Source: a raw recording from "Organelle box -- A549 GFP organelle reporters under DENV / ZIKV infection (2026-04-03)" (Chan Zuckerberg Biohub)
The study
Live A549 human lung adenocarcinoma cells, each well carrying one GFP-tagged organelle marker, were imaged in 3D every 6 h on a spinning-disk confocal, either uninfected (two replicate wells) or infected with dengue or Zika virus. The collection allows organelles to be compared across these conditions.

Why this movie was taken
It is one uninfected control field, from well B2. Nobody chose it for what it shows, and it may be uneventful. Two grey panels show the same field. Left: GFP-tagged NCLN, a marker for endoplasmic reticulum, as a maximum projection that may not span the cells' whole depth; it is reduced in size and shown with gamma 0.7, and the brightest parts can saturate. Right: label-free phase reconstructed from brightfield, one plane. Scale 0.352 µm per pixel. There are only 4 frames, at 0, 6, 12 and 18 h after the first, so cells can move, divide or detach unseen between them. Filming began a few hours after virus was added to the infected wells. Contrast is fixed; bleaching, drift and focus are uncorrected. Nuclear and membrane predictions are not shown. Fields of one well may overlap.

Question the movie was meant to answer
Without virus, do the NCLN signal, cell shape, cell number or cell positions change over 18 h, and if so how?

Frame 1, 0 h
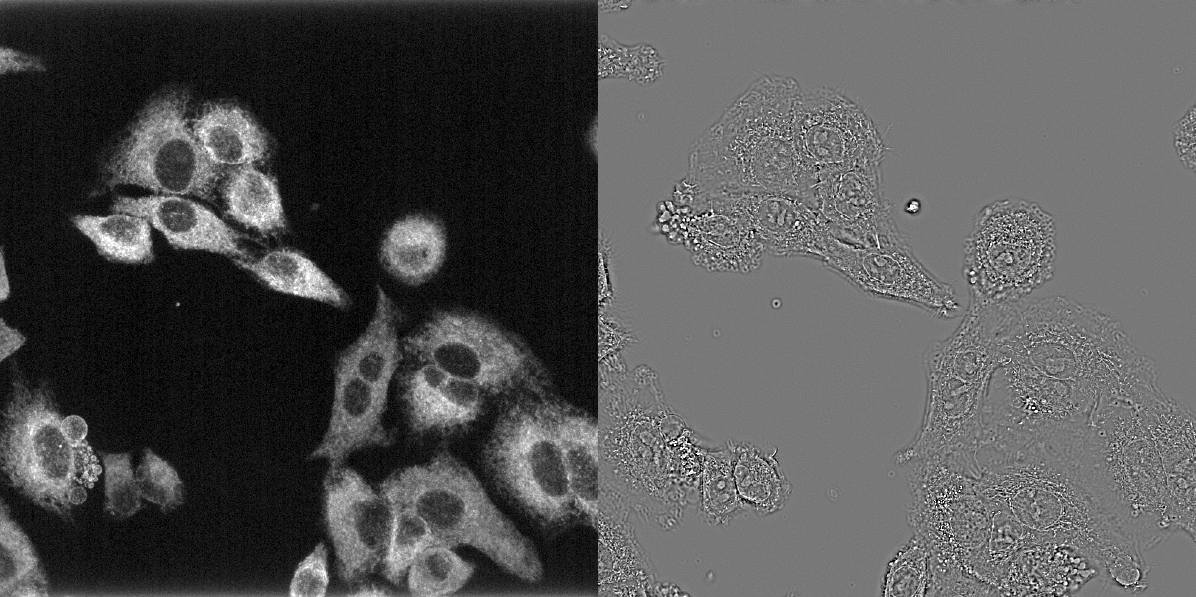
These A549 cells, a lung adenocarcinoma line with alveolar type II-like features, carry GFP on nicalin (NCLN), an ER membrane protein. In other work, nicalin partners with NOMO and TMEM147 near the Sec61 channel, in a complex that helps make multi-spanning membrane proteins [PMC7505659]. Dengue and Zika viruses remodel ER membranes to build replication sites, so this uninfected well shows how much the ER and the population change without virus.

The cells now form loose islands with open substrate around them, leaving room to spread, migrate and divide. Their ER looks ordinary: NCLN surrounds dark nuclei, marks some nuclear rims, and thins toward the periphery, while phase shows flat lamellae extending beyond the detectable ER. Thicker cell centres probably add to that gradient in projection. NCLN brightness differs between neighbours, through expression, thickness or both.

One spindle-shaped cell appears to hold two nuclei, perhaps from failed cytokinesis, although two closely apposed cells are possible. A cell whose compact, rounded ER stands apart is not fully isolated: in phase its broader ruffled margin touches the spindle cell. Its single nucleus still shows nucleoli, so it is in interphase and only partly spread, not in mitosis. In the lower island, one NCLN-rich cell has a small rimmed body beside its main nucleus, a micronucleus, a second nucleus or a vacuole. To one side, a large cell carries a cluster of NCLN-rimmed round bodies that could be blebs or fragments of a dying neighbour, so some stress or death may exist even without virus; two small, flat, dimmer cells lie beside it.

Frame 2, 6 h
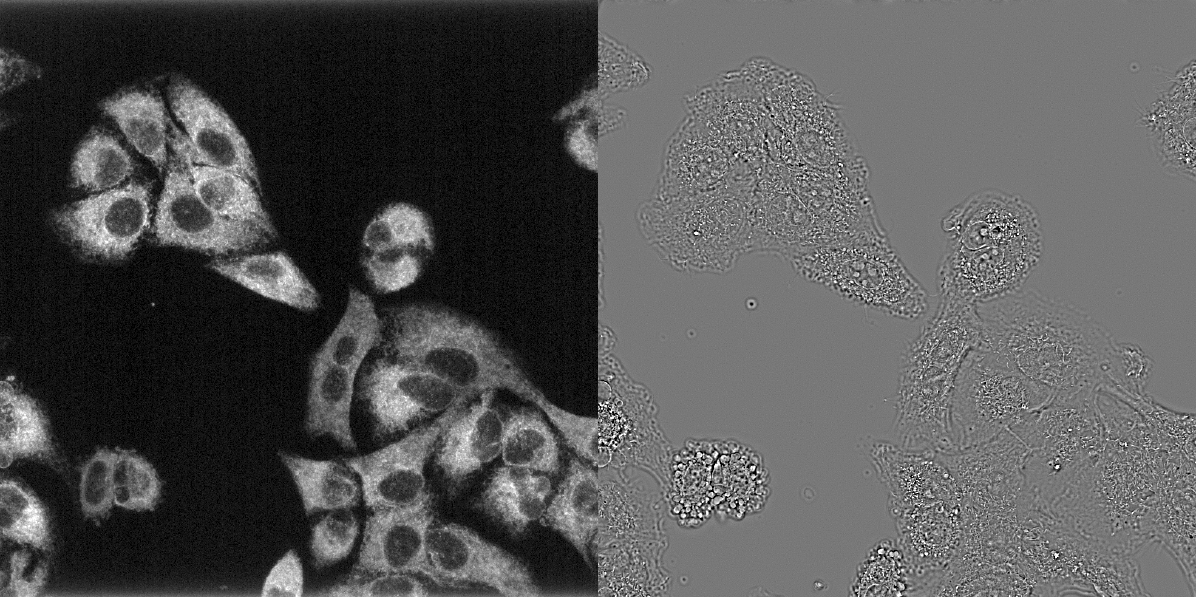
Without virus, the population keeps dividing and rearranging. The compact cell beside the spindle cell has become two NCLN-rich lobes. Phase shows two nucleolus-bearing nuclei where there was one, and a dark seam divides the ER, so these are most likely daughters of an unseen division. The upper island holds about seven nuclei instead of six, which fits another division, though a cell could have joined. Its cells have packed together under a smoother, broad lamellar margin, and the lower island has also shuffled, so identities there are uncertain.

The spindle-shaped cell still carries two nuclei in continuous ER, strengthening the binucleate reading.

The large cell with the round bodies has crawled away from the small pair by roughly 18 µm, allowing for stage drift, and similar NCLN-rimmed bodies now lie over it. They are therefore attached to it or being engulfed, since epithelial cells can clear dying neighbours, or they are its own blebs. Its lamella still reaches the small pair, which stayed in place but became rounded and densely granular in phase. Their ER still surrounds distinct nuclei, so this could be stress, vacuolation or retraction, not proven death. Elsewhere, NCLN remains reticular and perinuclear, with no collective change in brightness.

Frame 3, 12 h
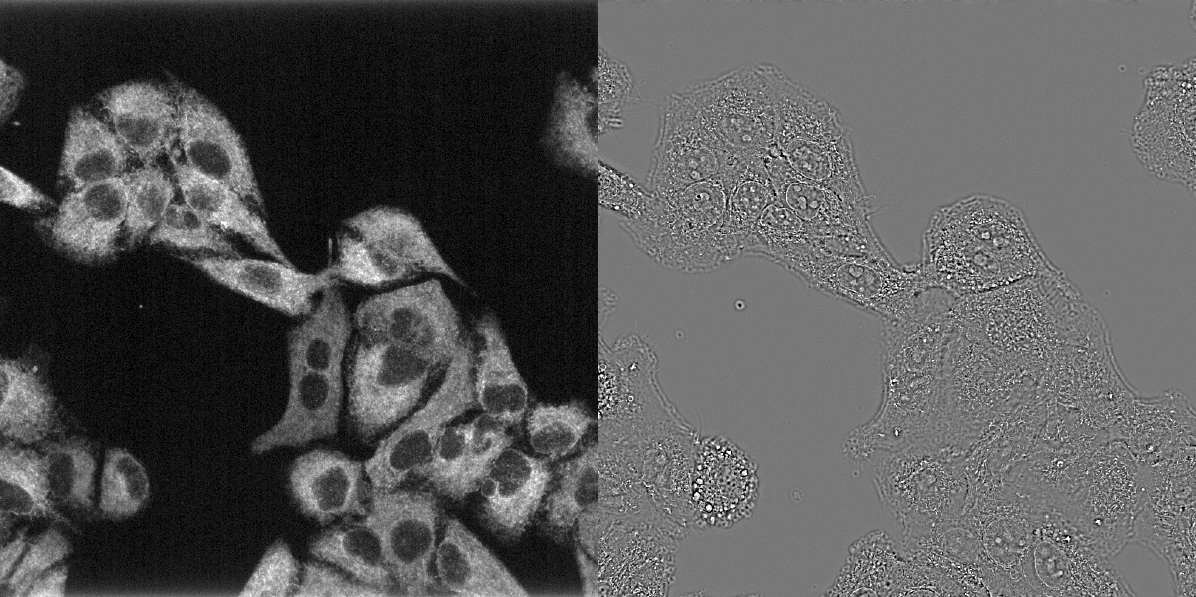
The uninfected cells keep spreading and making contacts, so the two main islands are now joined. The upper island's tip cell has advanced toward the lower island, leading across the gap, and reaches through a narrow, NCLN-containing bridge to the former two-lobed pair while touching the binucleate cell. Two island-mates are already sending thin ER-filled processes along beside it. The pair itself has flattened into a broad cap against the lower island, as expected of daughters respreading after division; their ER boundary is no longer clear, though phase still suggests two nuclei. The upper island now shows about eight nuclei, so another division is possible, but a cell could have emerged from overlap or joined, and a spindle-shaped cell is touching the island's outer side.

The binucleate cell keeps both nuclei and extends a new tail, but its nuclei shift only about 4 µm once stage drift is allowed for, so it is reshaping more than travelling. Its large neighbour has drawn in its ER to a crisp border and looks thicker and more granular in phase, with an indistinct nucleus; contraction, overlap with the cell below or early rounding could explain this.

In the granular pair, one cell remains rounded and vesicle-rich, while its likely partner looks flatter beside the lower-left group. Intact perinuclear ER in both weakens imminent death. One lower-island nucleus has a small NCLN-rimmed body beside it, perhaps a micronucleus or a vacuole. Overall, the ER stays perinuclear, without a clear shared brightness shift.

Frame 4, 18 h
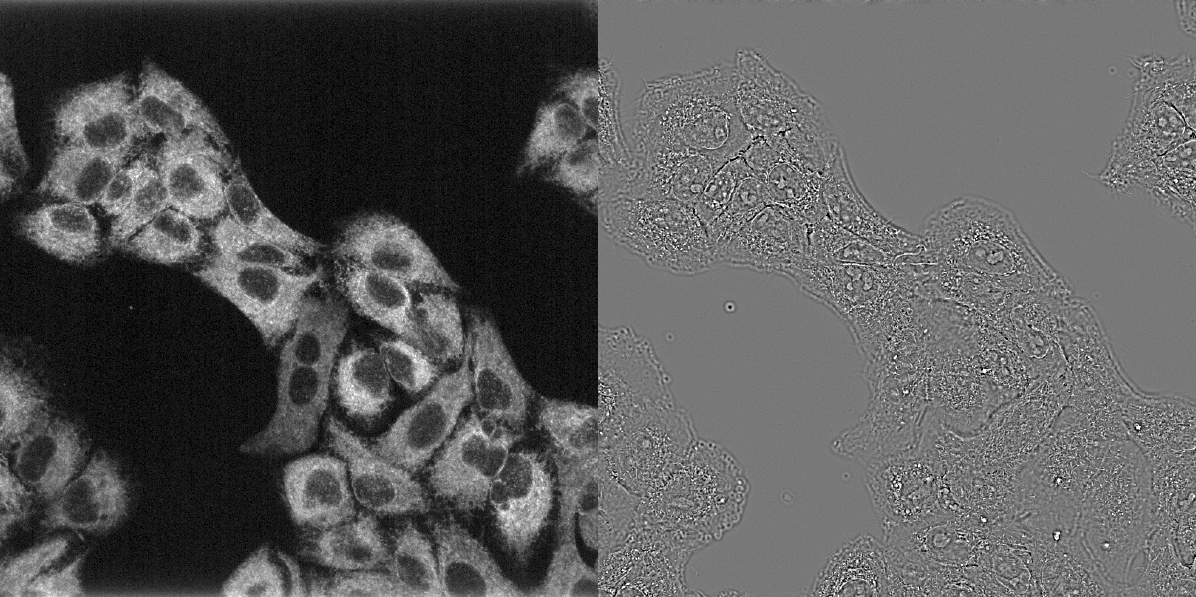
Without virus, the population has kept growing and closing its gaps. The upper island and its bridge now hold about eleven nuclei instead of eight. Where the tip cell led, two nuclei lie side by side across a sharp border in phase, with a third farther back along the outer margin. They could be daughters of an unseen division, or the tip cell and an island-mate that followed the process it had already sent along the bridge; the spindle-shaped cell that touched the island may also have joined. Together these moves have turned the narrow bridge into a broad, multicellular band under a continuous lamellar margin.

The cap now clearly shows two nuclei, supporting the daughter-pair reading. Beneath it, where one NCLN-rich cell lay, two cells with dense NCLN face each other across a seam, perhaps also recently divided. The large cell above them now has an irregular nucleus, so it did not visibly complete a division. The binucleate cell keeps both nuclei and its ER has become dimmer, so neither its division nor its death is evident.

At the lower-left group, the rounded, vesicle-rich cell is replaced by a flat, ruffled one beside its likely partner. If it is the same cell, it recovered, which argues against stress leading to death.

ER remains reticular and perinuclear. Mean NCLN brightness over ER-filled areas has slipped by only about 8% since the start, within what spreading thinner or bleaching could give: over 18 h, cell number, shape and contacts changed far more than ER organisation.

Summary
Nicalin sits in the ER membrane; in other work it belongs to a Sec61-associated complex that helps make multi-spanning proteins [PMC7505659]. In these A549 cells the ER stays reticular and centred on the nucleus while the cells divide, crawl and make contacts.

At 0 h they form loose islands. By 6 h a compact cell with one nucleus has become two NCLN-rich lobes, each with a nucleus, most likely daughters of an unseen division, and the upper island has packed together. At 12 h the island's tip cell, having led across the gap, has bridged to the former two-lobed pair and the binucleate cell. By 18 h the bridge is a broad multicellular band. The upper island and bridge rise from about six nuclei to seven, eight and eleven. Division probably contributes, but a spindle-shaped cell touching the island's outer side at 12 h may also have joined. A granular pair at 6 h gives way to flat, ruffled cells by 18 h, so its stress did not visibly end in death.

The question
Largely answered for this field. Positions and shapes clearly change without virus: the islands are separate at 0 and 6 h, linked at 12 h and broadly joined at 18 h, while the compact cell gives way to flat, spread cells. The stage drifted about 16 µm, so only movement relative to the substrate counts. In the area visible in all four frames, cells cover about 48% of the substrate at 0 h and 60% at 18 h, and nuclei rise from roughly twenty to roughly thirty. No division was captured, so proliferation and immigration cannot be fully separated. NCLN keeps its perinuclear, reticular pattern in all four frames, but the area it fills grows from about 30% to 44%. Its mean brightness within that area falls about 8% and the brightest 5% falls about 13%; a second field of this well dims similarly. Spreading thinner, bleaching or focus could each cause that, so it is not evidence of lower NCLN expression. One field cannot represent the whole uninfected condition.

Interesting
1. One cell carries two nuclei at every time point, shifts only about 7 µm in 18 h and does not visibly divide. Its NCLN starts near the field's typical level and falls by about a quarter, more than the field does. It may have failed cytokinesis and then arrested, or be spreading thin or losing expression. Two nuclei in one cell: fairly confident; arrest: a guess. Frequent imaging with a cell-cycle reporter, DNA content and p21 staining would test this.

2. The granular, rounded pair at 6 h leaves one such cell at 12 h and none at 18 h, when two flat cells lie side by side there. This could be reversible vacuolation, lipid storage or stress. Next to it, a large cell carries NCLN-rimmed round bodies at 0 h, and similar bodies lie over it after it crawls away by 6 h, so it may be clearing a dead neighbour or blebbing itself. Identity across the gaps is only moderately certain. Imaging every few minutes with lipid, lysosome and caspase reporters would separate these.

3. Some nuclei in the lower island look lobed or have small bodies beside them in every frame, already at 0 h. They could be micronuclei after faulty segregation, or overlapping nuclei and vacuoles in projection. Confidence is low. DNA and lamin staining in full 3D stacks would decide, and would set the baseline for infected wells.

